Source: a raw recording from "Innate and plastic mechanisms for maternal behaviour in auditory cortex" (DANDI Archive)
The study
Pups away from the nest emit ultrasonic distress calls, and virgin female mice can learn to retrieve them while co-housed with a mother and litter. The authors image calcium in excitatory or inhibitory neurons of female auditory cortex during tones, recorded pup calls and tempo-morphed calls, to ask how much call sensitivity is innate and how experience and oxytocin shape it.

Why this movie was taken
It is one of many recordings, from a control for hearing calls under the microscope on three consecutive days without co-housing. This C57BL/6 female is pup-naive; this is day 3. Prototypical calls (most common interval between syllables) were played; the session label lists 71b, j6a and 61f. Sound times are not stored, so brightening cannot be matched to a call. In vivo two-photon imaging, one grey panel: a calcium indicator (type not recorded) in excitatory neurons brightens as calcium rises with firing. The clip is an excerpt (raw frames 550-783 of 1220), 232 frames about 0.26 s apart, 0 to 59.14 s on the clip's clock. A 3-frame running mean (0.8 s) and slight spatial smoothing blur fast events. Contrast is fixed; motion and bleaching are uncorrected. Scale is not recorded; the view may be rotated or mirrored.

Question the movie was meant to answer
Which excitatory neurons, if any, change in calcium signal during a session of prototypical pup calls in a naive female on the third imaging day, and when?

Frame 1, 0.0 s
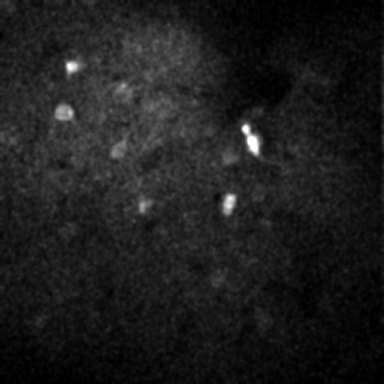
The excitatory neurons of auditory cortex are the cells on watch here, in a virgin female that has never cared for pups. Sound reaches them through the auditory thalamus and through neighbouring cortical cells, while local inhibition normally keeps their firing sparse. Each burst of spikes opens voltage-gated calcium channels, and the indicator brightens, then fades over a second or so as calcium is pumped out. The session asks which cells respond to pup calls of typical rhythm when the animal has heard them for three days but has had no co-housing experience.

At this moment most of the population is probably quiet: a handful of cell bodies stand out from dim neuropil, the mesh of dendrites and axons whose pooled signal gives the diffuse haze. A round soma and a tapering one, with what may be the base of a dendrite, show modest resting signal. The elongated, beaded pair beside the dark zone is saturated, and a few compact bodies are also bright. One frame cannot tell firing from high indicator expression, a calcium-overloaded cell, or autofluorescence; only a rise and fall will. The dark zone is probably the shadow of a surface blood vessel, so cells beneath it could be active yet unseen.

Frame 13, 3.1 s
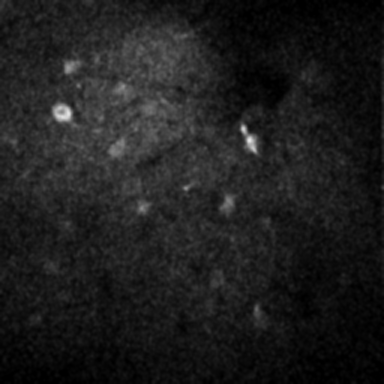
The round soma fires while several other neurons are already clearing calcium from earlier activity. It dims over the first two seconds, then its signal more than doubles between about 2.3 and 3.1 s as a ring around a dark centre. The indicator is probably excluded from its nucleus, so the ring is cytoplasm. Calcium entering during spikes best explains so fast a rise confined to one cell.

The elongated soma between the saturated pair and the deep dim region loses about 60% of its signal along a smooth curve (time constant about 1.5 s), and the compact body near the round soma loses about half, as expected when pumps and exchangers clear calcium after a burst. Movement adds something: the tissue slides by about a tenth of a soma's width, the pair steps down abruptly near 2.5 s, and a short fragment, probably dendrite or axon, appears. Somata are about 10 µm across and change little with shifts of a few microns, whereas micron-sized processes can come and go (PMC7318612). The neuropil shows no shared surge, so this activity belongs to single cells.

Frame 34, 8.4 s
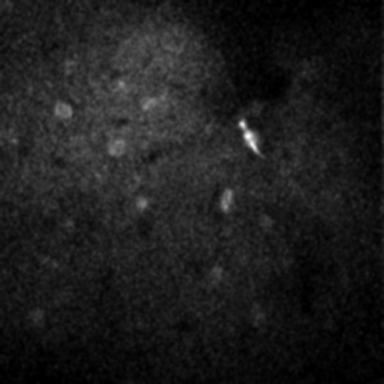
The round soma has fired and its calcium is now being cleared. Its signal falls smoothly from 3.3 s to 8.4 s, with a time constant of roughly five seconds and an unchanged outline, while a neighbouring ring-shaped soma keeps nearly the same brightness. A shared loss of focus therefore cannot explain the fall. Half-decays of about 0.5 to 1.8 s have been reported for GCaMP6s in cortex (PMC4177405), so this slower course suggests continued spiking during the decline, a slow indicator or strong calcium buffering.

Two other cells fire in turn. The saturated pair dims to about 4.9 s, then nearly triples between 5.1 and 6.1 s as a thin tail appears, probably its own neurite filling with calcium. The elongated soma triples between 5.6 and 7.2 s and is already falling by 8.4 s. Their onsets differ by most of a second and nearby outlines persist, so separate bursts fit better than one shift in depth, although depth may affect the thin tail. The neuropil shows no shared surge.

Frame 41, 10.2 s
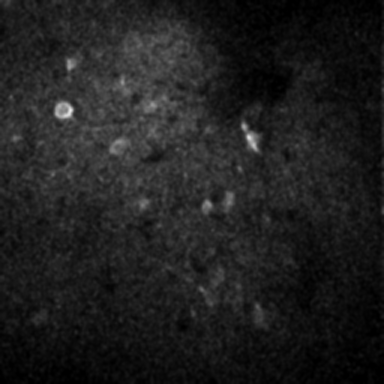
A wider wave of activity is building, with single cells firing on top of it. The neuropil, which pools calcium in many axons and dendrites, rises across the whole field from about 8.7 s and stands about 6% above its usual level at 9.2 and 10.2 s. In the same second and a half the round soma triples, from a faint disc at 9.0 s to a strong ring with a dark nucleus at 10.2 s. A wedge-shaped cell near it triples between 9.2 and 10.0 s, and a compact body beside the elongated soma rises from background.

Just before this the brain slides by about a fifth of a soma's width, the saturated pair dims during the slide, and thin neurite fragments appear by 10.2 s. Movement therefore contributes, and a bodily movement or change in arousal could itself drive such a shared rise; a sound is equally possible, since neither is recorded. A change of depth alone explains it poorly, because the neighbouring ring-shaped soma hardly brightens while these cells triple.

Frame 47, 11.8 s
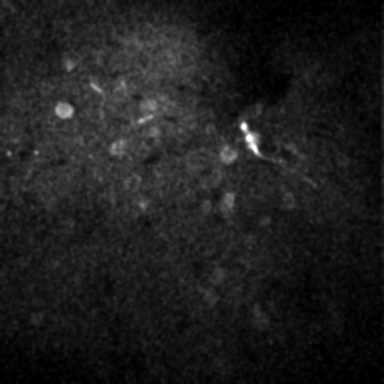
The shared wave crests and collapses, and individual neurons fire around it in sequence. The neuropil peaks near 10.8 s, about 13% above its usual level throughout the field, and is back to that level by about 11.5 s. This probably reflects many axons and dendrites active together, although a brightness change from movement is not excluded.

A small ring-shaped soma beyond the saturated pair brightens from 10.2 to 11.0 s and fades. A soma beside the pair, unseen at 10.2 s, rises between 10.8 and 11.5 s and holds as a ring, as a burst would make it. The pair itself climbs from about 11.3 s as its thin tail returns, and two straight neurite segments become bright by 11.8 s, either carrying calcium or coming into focus.

The round soma peaks near 10.5 s and then declines smoothly as its ring fills in. The tissue moves little sideways here, so this gradual fall fits calcium clearance better than a sudden new section through the cell.

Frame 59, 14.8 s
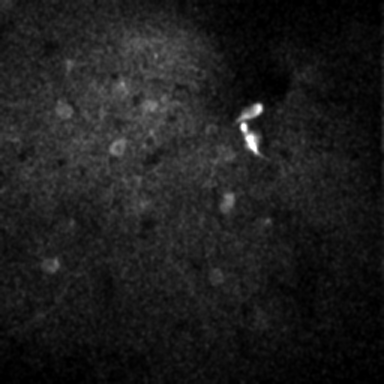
The teardrop-shaped cell at the edge of the dark zone fires strongly. Its signal rises about eightfold between 11.8 and 12.8 s, outlining a ring, sags by roughly a quarter by 13.8 s and climbs again by 14.8 s. Two bursts in quick succession explain this better than a steady plateau, or than a bright cell settling into focus.

The saturated pair is still climbing as the interval opens and levels off near the display ceiling by 12.5 s, with its long tail fully lit. It started a little before the teardrop, so the two neighbours may share input, but their later courses differ: only the teardrop sags and recovers.

Elsewhere calcium is being cleared at different rates. The straight neurite segments peak near 12.3 s and are nearly gone by about 14 s, the soma beside the pair fades over several seconds, and the round soma declines gradually while its ring-shaped neighbour persists. Thin neurites are expected to clear calcium faster than somata, although they also leave focus more easily. Far from these cells another soma brightens between 14.3 and 14.8 s, probably a burst onset. The neuropil shows no shared surge.

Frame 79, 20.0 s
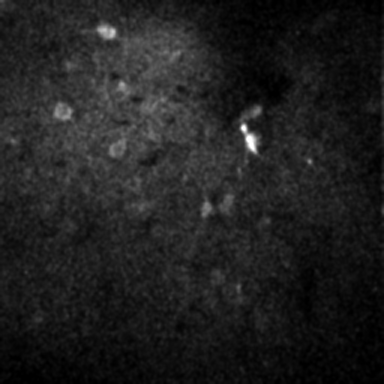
Neurons fire one after another, and the interval ends with a second shared wave. The teardrop-shaped cell loses most of its signal by 20.0 s along a smooth curve with a time constant near five seconds, so its spiking has tapered off and its calcium is being cleared.

The soma that appeared far from these cells fades by 16.6 s, as a neighbour beyond it rises from 15.4 s, peaks around 16.6 to 16.9 s and decays over two to three seconds. Both outlines hold, so these look like separate bursts. The saturated pair brightens a little further at 16.1 to 16.9 s, and its tail and branched processes show clearly then, as they would if the pair fired again and loaded its own neurites.

Between 19.2 and 20.0 s the neuropil rises throughout the field to about 7% above its usual level. The round soma becomes a bright ring, the compact body beside the elongated soma reappears, and a bright soma with a process emerges elsewhere. The first two also rose with the neuropil near 10 s. A common input could recruit them together; a slight tissue movement at the same time may add to it.

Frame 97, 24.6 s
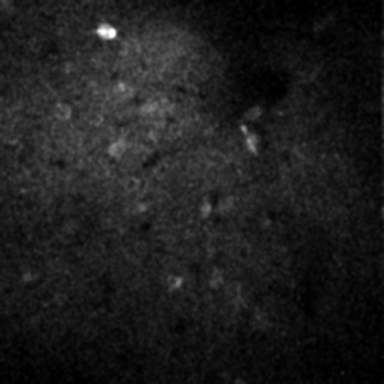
The soma with the process, which emerged at about 20 s, is now the strongest signal in view. It stays bright to 24.6 s, with a dip near 21.5 s, and resolves into two lobes that rise together, either one cell or two touching ones. Sustained spiking could hold calcium this high; a strongly labelled cell settling into focus remains possible.

The first shared wave subsides by about 22 s, and a smaller one lifts the neuropil about 6% near 23.6 s. A soma deep in the dim region and another far from it brighten twice in step, near 21.8 s and again near 24 s. Their timing with the second wave suggests that both are recruited by the same input.

The round soma loses half its brightness between 20.0 and 20.7 s, while its ring-shaped neighbour persists: a brief event, perhaps sharpened by movement. The compact body instead peaks at about 21 to 22.3 s and then fades, so these two share an onset but not a course. The saturated pair dims smoothly to about a third while keeping its outline (time constant about 3.5 s), which is the pattern expected of calcium clearance.

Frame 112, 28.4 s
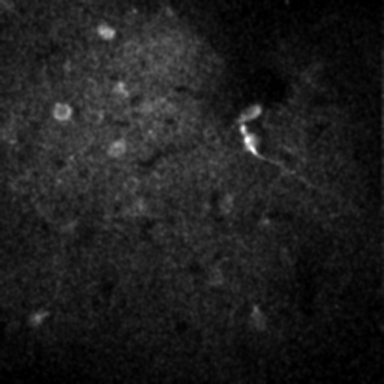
Several neurons fire within about a second and a half of one another. The teardrop-shaped cell, faint until 26.6 s, more than quadruples by 27.6 s, and a fan of thin processes spreads from its tapered end at that moment. These are probably its dendrites, loaded by back-propagating spikes, though they may partly have come into focus. The round soma climbs from about 27.1 s to more than four times its resting level. A far-off soma and the tapering cell deep in the dim region follow from 27.0 to 27.6 s, and the saturated pair flares from 27.9 s with its long, thin tail.

The first of these rises begin before the tissue shows a small slide at about 28.4 s, so movement did not start them. The dark vessels and ring-shaped cells around them keep their outlines. Shared input, whether from sound, arousal or local connections, is a plausible cause.

The two-lobed soma does the opposite and falls by nearly half after 26.6 s. It may have paused and cleared calcium, perhaps under inhibition, or drifted in focus. The possible burst deep in the dim region has faded by 25.9 s. The neuropil rises by no more than about 3%.

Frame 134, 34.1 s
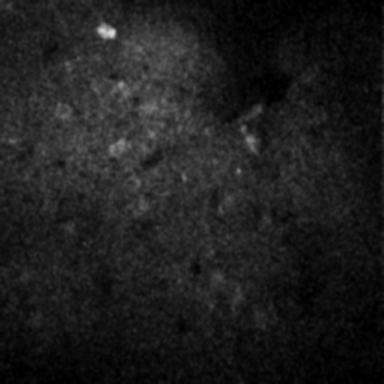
The neurons that fired near 28 s now clear their calcium, while a different group becomes active. The saturated pair fades with a time constant of about five seconds and the teardrop-shaped cell with one of about three. The far-off soma falls over a few seconds, and the round soma interrupts its decline with a small second rise at about 30.2 s. The pair's thin tail leaves view first, by 29.4 s, as a thin process should if it sheds calcium faster than a soma. These unequal courses fit clearance in each cell better than one slow drift out of focus.

The neuropil swells throughout the field to about 9% above its usual level near 30.5 s. With it the two-lobed soma regains its brightness from 29.7 to 30.5 s. The compact body beside the elongated soma, the soma deep in the dim region and another far soma all rise from near background between 29.7 and 31 s. The same cells were active from about 20 to 24.6 s, so they may share an input. The tissue slides by about a tenth of a soma's width at this time, so focus may contribute, most of all for the two-lobed soma.

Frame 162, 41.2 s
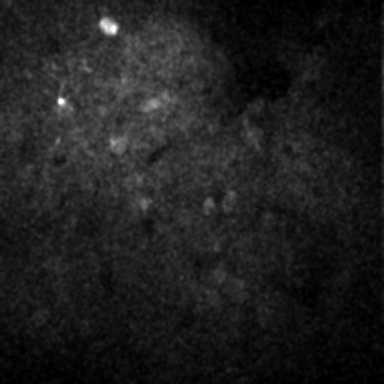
The group linked to the shared waves becomes active again. The neuropil rises about 5% between 34.6 and 35.8 s, and the deep soma and a far soma brighten with it, then fade by 38 s. The compact body beside the elongated soma flickers at 35.3 to 36.4 s, falls back, and becomes distinct again by 39.9 s with another rise of about 4%. The elongated soma nearer the dark zone recovers modestly and unevenly from 37 s. The saturated pair sinks to about an eighth of its early brightness without leaving the plane, so its brightness depends on activity and not only on strong labelling.

The two-lobed soma holds a long plateau, from sustained firing or strong labelling.

By 41.2 s the brain has moved, by about a quarter of a soma's width. The two-lobed soma, the pair and a dark, vessel-like slit all shift the same way, and the nearest ring-shaped soma is recut into a wedge. A bright spot with a thin process appears from 40.4 s at the edge of the round soma, whose own outline is hard to see; it is probably a neurite filling with calcium or entering the plane. The elongated patch that brightens with it is equally uncertain.

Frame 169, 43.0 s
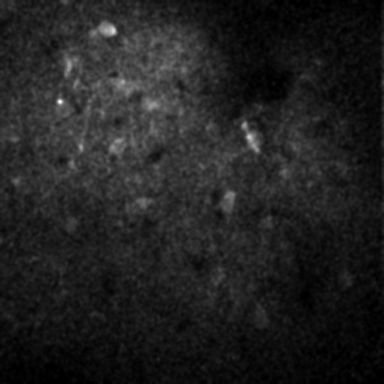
A movement and a shared rise in activity overlap, so firing and focus are hardest to separate here. The brain drifts back from its displacement while the neuropil climbs throughout the field, from about 2% above its usual level at 41.7 s to 10% at 43.0 s. The saturated pair triples between 41.5 and 42.5 s. It first looks thin and beaded, which suggests a different section through it, but it stays bright as the tissue settles, so calcium has probably entered too. The wedge-shaped cell near the round soma also rises steeply from 41.7 s, with short branches showing, and a long, thin neurite appears by 43.0 s.

The elongated soma and the compact body beside it part ways. The first becomes a ring at 42.0 s and then a fuller body, more than doubling. The second fades into the background by 43.0 s. The two-lobed soma loses about a third of its signal. Opposite changes in neighbours could reflect firing in one and clearance in the other, but recutting during the movement weakens that reading.

The nearest ring-shaped soma recovers its ring by 41.5 s, so its wedge shape came from movement. The elongated patch becomes compact, then fades.

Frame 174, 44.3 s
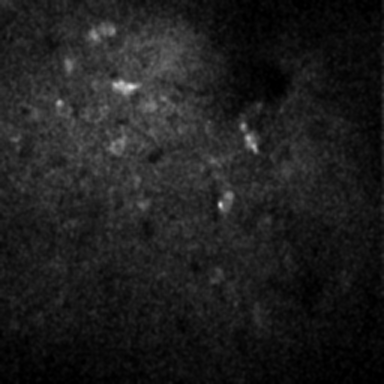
The shared wave peaks and lights up fine neurites as well as somata. The neuropil reaches about 11% above its usual level at 43.3 s and has largely subsided by 44.3 s. At its crest, branched neurites stand out between the saturated pair and the elongated soma, and mostly fade within a second. Many axons and dendrites are probably active at once, although micron-sized processes are also the structures most sensitive to movement.

An elongated cell between the two-lobed soma and a ring-shaped soma is the strongest new signal. It more than doubles between 43.0 and 44.0 s and is starting to dim by 44.3 s; its spiky outline and the fine process beyond its pointed end look like a neuron with its proximal dendrites loaded. Next to the two-lobed soma a separate neighbouring soma fires, peaking near 43.5 s and falling by a third by 44.3 s. The two-lobed soma meanwhile goes on dimming smoothly, as in calcium clearance.

The elongated soma near the dark zone hardly changes, but a small, intense spot grows on its flank to 44.0 s. Calcium throughout a soma should brighten it more evenly, so an adjoining neurite is likelier.

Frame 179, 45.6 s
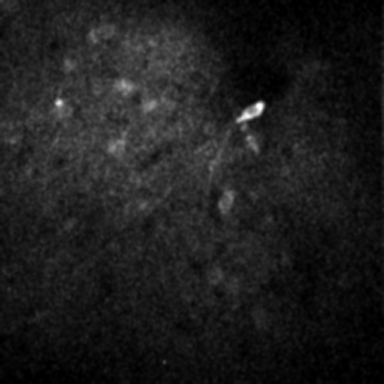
The teardrop-shaped cell at the edge of the dark zone fires in a third episode. It is a faint outline at 44.5 s, climbs from 44.8 s and is about eight times brighter by 45.6 s, with a darker nucleus. Its shape barely changes after 45.1 s while brightness keeps rising, which favours calcium entry over a new optical section. Thin processes in line with its tapered end become clear by 45.1 to 45.3 s, as they did when it fired near 27.6 s. They are probably its dendrites, loaded by back-propagating spikes.

Other cells are clearing calcium. The saturated pair dims by about a third, the two-lobed soma keeps fading to a hollow outline, and the elongated cell near it falls steeply and loses its spiky outline as its fine processes dim. The flank spot on the elongated soma near the dark zone halves while that soma persists, supporting an adjoining neurite. A compact spot on the rim of the round soma doubles abruptly by about 45.3 s, and the soma brightens weakly with it, so the spot may be one of its own processes or a neurite touching it. The neuropil shows no shared surge.

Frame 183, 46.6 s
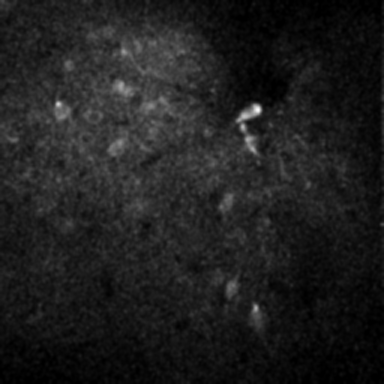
Activity moves to the deep dim region while the teardrop-shaped cell begins to clear its calcium. One deep soma rises from near background at 45.6 s to a peak at about 46.3 s. Its tapering neighbour, faint until 46.1 s, more than doubles by 46.6 s, brightest at its pointed end. The stagger of about half a second suggests separate bursts, perhaps with shared input; the bright tip could be the base of a dendrite loaded more strongly than the soma, or part of the cell nearer focus.

The teardrop-shaped cell stays near its peak until about 46.1 s, then dims slightly as its nucleus fills in, and the process in line with its tip fades first. Thin dendrites can clear calcium faster than somata, so this order fits the end of a burst, though loss of focus in the process is possible.

The saturated pair starts to brighten by 46.6 s as its thin tail reappears. The round soma rises by about half as the spot on its rim fades, and a small, compact soma with a fine neurite comes up elsewhere. These rises begin within about half a second of one another, but the neuropil lifts by only about 3%.

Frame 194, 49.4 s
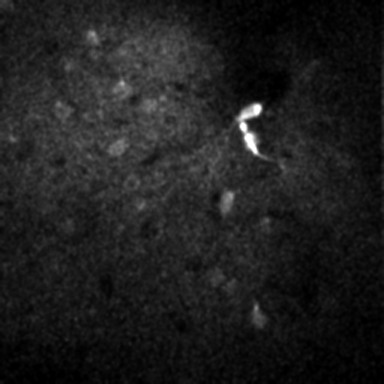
The saturated pair and then the teardrop-shaped cell fire, in turn and not together. The pair triples between 46.6 and 47.6 s as its long tail fills, and stays bright; the tail is brightest near 47.6 s and shortens within a second, as a thin process would if it cleared calcium faster than the soma. The teardrop-shaped cell meanwhile loses about 40% of its signal, to a low near 48.4 s, then rises two and a half times to near saturation at 49.4 s. A faint process again trails from its tapered tip, probably its dendrite.

The elongated soma between the pair and the deep dim region doubles from 48.1 to 49.2 s, a likely burst. The soma next to the former two-lobed cell fires again, peaking near 48.6 s, and a compact soma near it flares at 47.1 s and fades within two seconds.

Of the two deep somata, one decays over about two seconds, while its tapering neighbour stays bright, as if it kept firing. The round soma returns to a faint ring. The neuropil lifts by only about 4%, so this interval is mostly activity in separate cells.

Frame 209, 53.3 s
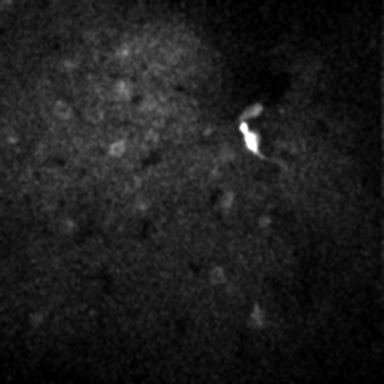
A further shared wave passes while the teardrop-shaped cell clears calcium from its latest burst. The neuropil swells to about 9% above its usual level near 50.4 s and is back by about 52 s. At its crest a soma beside the saturated pair fires. It appears from 49.7 s, peaks at 50.4 to 50.7 s within a spray of fine processes radiating from it, and decays with a time constant near two seconds. A soma lighting up with its own dendrites is the simplest reading, though these thin processes could be partly brought in by movement.

The teardrop-shaped cell falls steadily from near saturation (time constant about 2.5 s), keeping its outline, while the adjacent pair stays bright and even rises from about 51 s with its tail. That independence argues for real activity in each cell.

The elongated soma toward the deep dim region loses about half its signal by 50.7 s and then stays low, a normal pace for clearance. A compact body far from the dark zone flares with fine processes at 51.2 s, and a second compact soma farther on peaks at 52.0 to 52.5 s, so several cells fire in and just after the wave.

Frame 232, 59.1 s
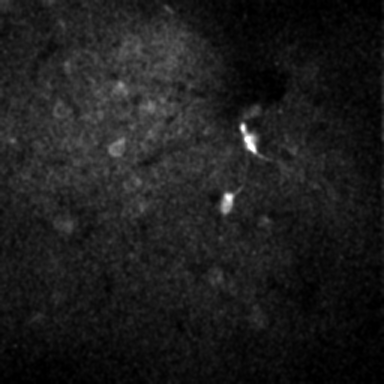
The elongated soma midway between the saturated pair and the deep dim region fires a strong burst as the clip ends. It has faded into the neuropil by about 57.6 s, then rises some eightfold between 58.1 and 58.9 s and holds at 59.1 s, with a thin process running toward the pair. Back-propagating spikes could load that process, likely a dendrite. Nothing around it changes comparably, so calcium entry is the best explanation. The pair rebrightens about half a second later, from 58.9 s, as its tail returns: a second cell firing in close succession. The clip ends before either decay.

Before that, the population is mostly clearing calcium. The pair dims smoothly by about half from 53.5 to 58.4 s, the teardrop-shaped cell drifts down to a faint outline, and the tapering soma in the deep region fades. A deep soma rises and falls near 55.3 s, probably a small burst. A transient straight neurite and a ring-shaped soma that shows a tapered corner are ambiguous between dendritic signal and slight movement.

The neuropil stays at or below its usual level, so the final burst belongs to single cells. Without sound times, none of it can be called a response to pup calls.

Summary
Excitatory neurons of auditory cortex receive sound through thalamus and neighbouring cells, while inhibition keeps firing sparse. Spikes admit calcium, which brightens the indicator until the calcium is cleared. Here activity runs on two levels. At least fifteen cells brighten and fade in place, typically rising within about a second and decaying over one to six. And the neuropil swells throughout the field in brief waves, about 13% above its usual level at 10.8 s, 7% at 20.0 s, 6% at 23.6 s, 9% at 30.5 s, 5% near 35 s, 11% at 43.3 s and 9% at 50.4 s.

The teardrop-shaped cell beside the dark zone is the clearest example. It fires at about 12 to 15, 27, 45 and 49 s, and fades with time constants of about 2.5 to 5 s. The round soma fires near 3, 10, 20 and 28 s, with time constants of four to six seconds after the larger events. The elongated midway soma fires near 7 and 49 s, probably also near 16 and 43 s, and most strongly at 58 to 59 s. The saturated pair rises near 5.5, 12, 28, 42, 47 and 59 s and sinks about eightfold in between.

Depth shifts are a smaller factor than they look. Dark vessels, unlabelled nuclei and silent ring-shaped cells keep their places and outlines whether the pair is bright or dim. Real slides of the tissue occur at about 8.5 s and 41 to 42.5 s, where firing and focus cannot be fully separated.

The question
The movie answers which cells and when, but not why. The teardrop-shaped cell, round soma, midway soma and saturated pair all very probably change their calcium, at the times above. So do the soma beside the pair (11 and 50 s), the compact body beside the midway soma (10, 20 to 23 and 30 s, with smaller rises near 36 and 40 s), an elongated cell near the two-lobed soma (44 s), two far somata in sequence (15 and 16.5 s) and two deep somata (46 s). The two-lobed soma is less certain: its long bright phase, from about 20 to 42 s, is either sustained firing or a well-labelled cell in focus. With no sound times, no silent baseline and one animal, none of this can be called a call response or an effect of the third day.

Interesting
1. The neuropil waves come at irregular gaps of about 4 to 9 s, and one group of cells (the compact body, a deep soma and a far soma) often rises with them. They could be responses to calls, changes in arousal, or spontaneous cortical events; movement may add to them. In the same animal the day before, waves also occur, up to about 16%, some with tissue movement, whereas another naive female shows almost none. I am confident that the waves are there and unsure of their cause. Align them to sound, pupil and body video.

2. Thin processes fan from the tapered end of the teardrop-shaped cell when it brightens, at 27.6, 45.1 and 49.4 s. This could be bursting that back-propagates into its dendrites. In visual cortex, dendritic signals are most tightly coupled to high-frequency somatic bursts (PMC6974354). I am fairly sure of the bursts and moderately sure of the dendrites. Image soma and process together with a calcium-insensitive marker.

3. The saturated pair behaves as an active neuron, or two touching ones: its two parts rise and fall together, and its tail brightens with them. On the previous day it is nearly dark for 12 s and then flares. Simple autofluorescence or fixed strong labelling would not do this. It is clipped at the display ceiling at its peaks, so its true amplitude is unknown. Record it at lower gain, with a z-stack to show whether it is one cell.

